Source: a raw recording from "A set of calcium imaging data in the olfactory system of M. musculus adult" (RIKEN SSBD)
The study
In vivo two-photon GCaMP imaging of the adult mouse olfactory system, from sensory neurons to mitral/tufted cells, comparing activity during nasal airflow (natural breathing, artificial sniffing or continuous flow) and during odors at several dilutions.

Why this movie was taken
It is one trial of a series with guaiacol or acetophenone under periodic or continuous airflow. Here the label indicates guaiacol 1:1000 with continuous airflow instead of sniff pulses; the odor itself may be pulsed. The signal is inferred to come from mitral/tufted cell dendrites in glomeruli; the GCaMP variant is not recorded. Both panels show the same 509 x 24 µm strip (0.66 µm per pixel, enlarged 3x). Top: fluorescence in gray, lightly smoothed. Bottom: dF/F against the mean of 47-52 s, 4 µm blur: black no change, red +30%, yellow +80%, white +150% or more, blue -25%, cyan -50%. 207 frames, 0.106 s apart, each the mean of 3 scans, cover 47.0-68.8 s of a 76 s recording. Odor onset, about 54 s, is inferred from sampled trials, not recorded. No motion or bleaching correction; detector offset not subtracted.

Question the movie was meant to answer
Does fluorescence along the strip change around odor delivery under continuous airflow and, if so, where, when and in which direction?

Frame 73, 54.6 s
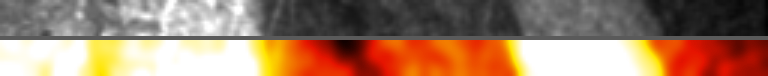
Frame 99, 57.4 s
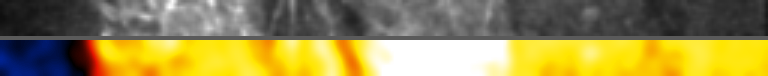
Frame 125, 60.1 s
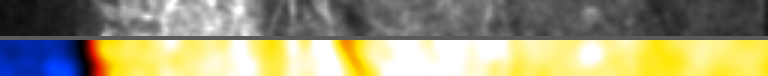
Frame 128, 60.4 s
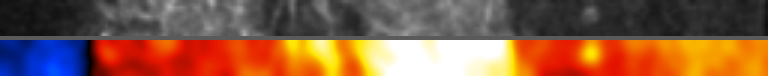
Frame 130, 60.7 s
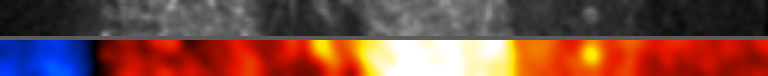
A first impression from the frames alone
One domain sums odor pulses into a plateau and outlasts the last pulse by more than 8 s. Seen: this domain stays near baseline at 54.5 s while its neighbours step up. It then fills in over several pulses to the scale's top, shows only small late ripples, and is still about +60% at 68.8 s inside unchanged borders. Known: GCaMP usually decays within a few seconds at most, so the indicator alone should not hold this signal, and neighbours with presumably the same indicator fall much faster. Inference: these dendrites behave like an integrator with memory, through self-sustained excitation among sister mitral/tufted cells, long-lasting transmitter or late-firing sensory axons. Odor held in the mucus near one receptor type could do the same. The notes report it in companion trials with both odors, so it may be a property of this glomerulus rather than of guaiacol.

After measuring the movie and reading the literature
One glomerulus stays lit long after odor ends
In one strip of a mouse's smell centre, one small region kept glowing for at least 8 seconds after the last odor pulse in all five trials examined, and in the two trials with pulsed airflow the afterglow still rippled with every sniff, but what sustains it was not tested.

Each glomerulus collects axons carrying one odor receptor and passes the signal to mitral and tufted dendrites. Does one glomerulus-sized domain here add up odor pulses and remember them? The deciding tests, imaging the sensory axons, monitoring the odor and blocking glutamate locally, cannot be run on these files, so the cause stays untested.

What is seen holds up. In trial 141 the middle domain starts about 0.1 s after some neighbours, reaches a plateau by about 57.5 s and still carries 40% of it at 68.5 s, more than 8 s after the last pulse; the last frame decodes to about +58%. The tail appears in 5 of 5 trials opened, with 18-61% left. They share one field, presumably one animal, so this is one place, not a class of glomeruli.

Two parts of the reading fail. Slow filling occurs in 2 of 5 trials; with acetophenone the first pulse overshoots. And the domain is not alone: its right neighbour has a shorter tail in 3 of 3 guaiacol trials and none in 2 of 2 acetophenone trials.

A dye ceiling is unlikely, because the same dendrites go nearly twice as high with acetophenone. Under periodic airflow the tail still swings at the sniff rate in 2 of 2 trials, and hardly at all in 3 of 3 continuous trials. Its absolute amplitude is about three times the pre-odor one, but relative to signal level it is slightly smaller, so I do not claim stronger gating. Averaging three scans, the strip format and the few-micron blur could not make a signal lasting seconds.

I infer that drive continues after the pulses, most likely because odor lingers or sensory neurons shut off slowly (about 55%). The neighbour's odor-dependent tail favours this, indirectly. Against it, the sniff rhythm in the tail comes about 0.3 s later than before odor, in 11 of 11 windows in each periodic trial, and periodic flow shortened the guaiacol tail but not the acetophenone tail. A standing discharge of the dendrites, cut back by each sniff, remains possible (about 30%). The neighbour's rhythm shifts too when it has a tail, so the shift is not special to this domain.

The nearest paper opened, PMC8059884, already describes slow returns after odor offset and slow rises in glutamate input to these dendrites. Closer titles on persistent discharge and an odor afterimage could not be opened. The source paper was not readable and may plot these traces. What is left is the many-second tail with two odors and its late sniff rhythm: a new case of a known kind.

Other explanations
Self-sustained mitral/tufted excitation or late glutamate (reader's favourite), about 30%. For: M holds with two odors and with both airflow modes (5 of 5 trials), and the half-cycle-late sniff rhythm fits inhibition chopping a standing discharge. Against: in D the tail depends on odor (3 of 3 against 0 of 2), and D's rhythm also shifts in the guaiacol tail (0.11 to 0.54 s) but hardly with acetophenone, which leaves no tail (0.10 to 0.14 s), so the shift is not unique to M. Not excluded; no test here separates it from input.
Slow or saturated indicator in M, about 7%. For: variant unknown; concave decay would fit compression. Against: M goes nearly twice as high with acetophenone and its tail swings about 20-24% peak to trough per sniff (twice amplitude/level).
Slow odor delivery (valve or tubing), about 6% alone. Against: with acetophenone D returns to baseline within about 1 s while M stays high; a leak would need M to be far more sensitive, which merges with the best explanation.
Motion, focus or bleaching, about 2%. A similar fractional ripple before and after odor would fit a multiplicative artefact; the phase shift does not, and C beside M shows almost no tail ripple in 143 (0.0007-0.0016). Sniff-locked apparent shift in the tail is 0.05-0.47 px, at most about 0.3 um, small against a 76 um region. Focus was not measurable.

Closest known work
PMC8059884 (opened, passages read), the nearest opened. Same: glomerulus- and odor-dependent 'prolonged increases that returned slowly to baseline after odorant offset' and slow 'facilitating' rises, already in the glutamate input to mitral/tufted dendrites. Differs: glutamate sensor, 2 s odor. Left as new: one domain lasting over 8 s with two odors, and its tail rhythm about 0.3 s later than before odor under pulsed clean air.
PMC6597857 (opened): artificial inhalation with GCaMP; some mitral responses outlast any sensory input. Single-inhalation scale, not many seconds.
PMC3578271 (opened): OFF responses in juxtaglomerular cells; different cells, transient.
Patterson et al. 2013, PMC3761593: title says odor representations 'persist as an odor afterimage'; tried, not available. Matsumoto et al. 2009, 'Odor-induced persistent discharge of mitral cells in the mouse olfactory bulb': citation only. Both titles are very close to the reader's idea, so the remaining novelty is uncertain.
PMC4735300 (abstract only): prolonged tonic responses from receptor termination kinetics in fly larvae.

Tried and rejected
Plateau as indicator or display ceiling: rejected, M goes higher with acetophenone. Slow indicator: largely rejected by swings within each sniff. Bleed-through from C or D: unlikely, tail phase is uniform inside M and jumps at its borders (a check picture). Airflow clearing odor: inconsistent between odors, one periodic trial each. Stronger relative airflow gating in the tail: rejected by; only absolute amplitude rises. Summation as a fixed property of the glomerulus: rejected, 2 of 5 trials. 'Unchanged borders': my edge measure is confounded by D's decline, not used. Processing: averaging 3 scans (0.106 s) blurs but cannot create seconds of signal or a 0.3 s phase shift at a 0.6 s cycle; a strip does not project across depth; the blur is a few um, so it cannot fill M from neighbours. The excerpt ends at 68.8 s, so the tail's end is unseen in 141, and trials before 47 s are unseen.

